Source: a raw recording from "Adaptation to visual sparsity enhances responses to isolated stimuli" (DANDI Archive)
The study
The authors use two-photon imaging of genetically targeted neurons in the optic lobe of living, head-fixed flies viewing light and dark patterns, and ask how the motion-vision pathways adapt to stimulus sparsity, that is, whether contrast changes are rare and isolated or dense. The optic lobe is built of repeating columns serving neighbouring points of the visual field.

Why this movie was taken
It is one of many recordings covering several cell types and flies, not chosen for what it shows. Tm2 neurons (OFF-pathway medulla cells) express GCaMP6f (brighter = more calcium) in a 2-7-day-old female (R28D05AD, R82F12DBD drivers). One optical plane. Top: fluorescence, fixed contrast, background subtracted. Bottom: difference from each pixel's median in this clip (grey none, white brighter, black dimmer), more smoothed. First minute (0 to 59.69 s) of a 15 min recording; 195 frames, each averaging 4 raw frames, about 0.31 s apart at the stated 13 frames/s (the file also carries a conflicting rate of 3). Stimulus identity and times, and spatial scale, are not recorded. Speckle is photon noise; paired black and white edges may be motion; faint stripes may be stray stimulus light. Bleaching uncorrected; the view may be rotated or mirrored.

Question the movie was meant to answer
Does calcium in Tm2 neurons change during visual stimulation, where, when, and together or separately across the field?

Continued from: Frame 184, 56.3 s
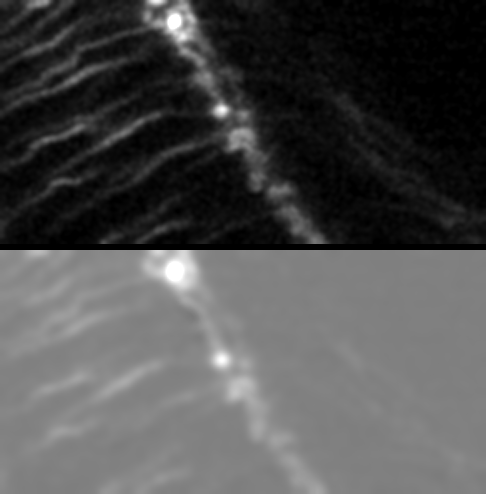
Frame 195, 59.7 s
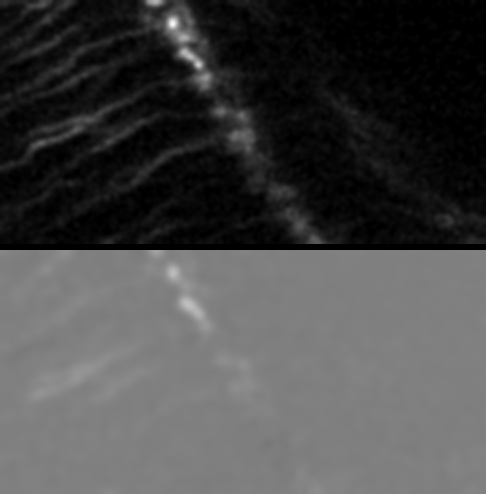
The fifth OFF wave reaches the lowest Tm2 columns, and local activity then flickers at the upper end. At 56.6 s the lower beads peak, with a process now clear leading into them, while the upper ones have largely fallen; by 56.9 s all are fading. Their weaker signal at 56.3 s was therefore just before the peak, yet the peak is the lowest of the downward waves in these columns. The tissue shift and the sampling may account for that, so it is not clear adaptation. Most of the row is near or below its median by 57.5-57.8 s.

At 58.5 s one of the uppermost beads is strongly raised while the middle columns and their processes sit below their median. It is almost back to baseline at 58.8 s and raised again at 59.1 s. By 59.7 s it is fading, and the next stretch of beads is weakly raised with several processes further down; the lowest stay near median.

These are short, separate events rather than a wave spreading along the row. L2 may be relaying local dimming, and light may be inhibiting the middle columns, but spontaneous input or a focus change could contribute. Similar local rises at 33.8, 35.4 and 52.0 s show no regular spacing, so they need not belong to the repeating stimulus. The second band fades after the wave and stays quiet.

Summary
Tm2 neurons relay local dimming: in other work, L2 contacts each columnar Tm2 cell, whose calcium rises to dark and falls to bright bars (PMC8371135) and whose lobula terminals contact T5. Here GCaMP6f reports calcium in a beaded layer, probably an inner medulla arbor layer, in the axon-like processes running toward it, and weakly in a second band, probably axons leaving through the chiasm. After a dim start many columns stayed raised for several seconds, with an abrupt drop at 4.3 s shared with two other flies; the tissue or focus was still settling. Waves then ran along the row about every 6 s in alternating directions: downward at 7.4-7.7, 19.4-19.7, 31.7-32.0, 43.7-44.0 and 56.0-56.6 s, upward at 12.9-13.5, 24.9-25.5, 37.2-37.8 and 49.2-49.8 s. Calcium usually returned near its median within one to two seconds. The 12 s cycle suggests a dark edge or bar sweeping back and forth. Weaker local activity occurred between waves, partly mixed with tissue movement.

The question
The movie answers partly. Tm2 calcium clearly changes in the beaded layer and the processes, and by about 25-55 per cent in the second band at every wave. Columns act in sequence rather than all at once: at 19.4 s the upper beads are strongly raised and the lowest near their median, and one sample later the lowest peak. The reverse order appears at 25.2-25.5, 37.5-37.8 and 49.5-49.8 s. Smaller groups respond alone, as at 33.8, 35.4 and 58.5 s. Without stimulus times, visual drive is inferred from the repetition, but Mi1 cells in another fly show alternating waves at the same pace, which supports it. Peaks in the lower columns were about 3.5 to 6.3 times above baseline with no steady decline: the waves at 37.5 and 56.6 s were weakest, and the one between them among the strongest. Adaptation to sparse or dense stimuli cannot be tested here.

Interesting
1. Some downward waves outlast others. After those at 19.7 and 44.0 s the lower columns held about 150 to 270 per cent above baseline for close to a second, with a second mid-row rise at 20.3 s; after the others they decayed faster. A stimulus component repeating every 24 s could explain this. Low confidence; stimulus logs would settle it.

2. Local groups respond outside the rhythm (20.3, 33.8, 35.4, 58.5 s), with beads and their axons often rising together while the tissue was nearly still at 33.8 s. Local dimming, spontaneous input or small focus changes could explain this. Low confidence; darkness controls and a calcium-insensitive marker would separate them.

3. The second band rises at every wave, mostly in time with the upper columns, but much less than the beads. If it is the Tm2 axon bundle, the signal leaves the medulla with weaker calcium in the axon than in the arbors, or the band is dim and partly out of focus. Moderately sure of the response, less of the cause. Single-cell labelling and voltage imaging would test it.

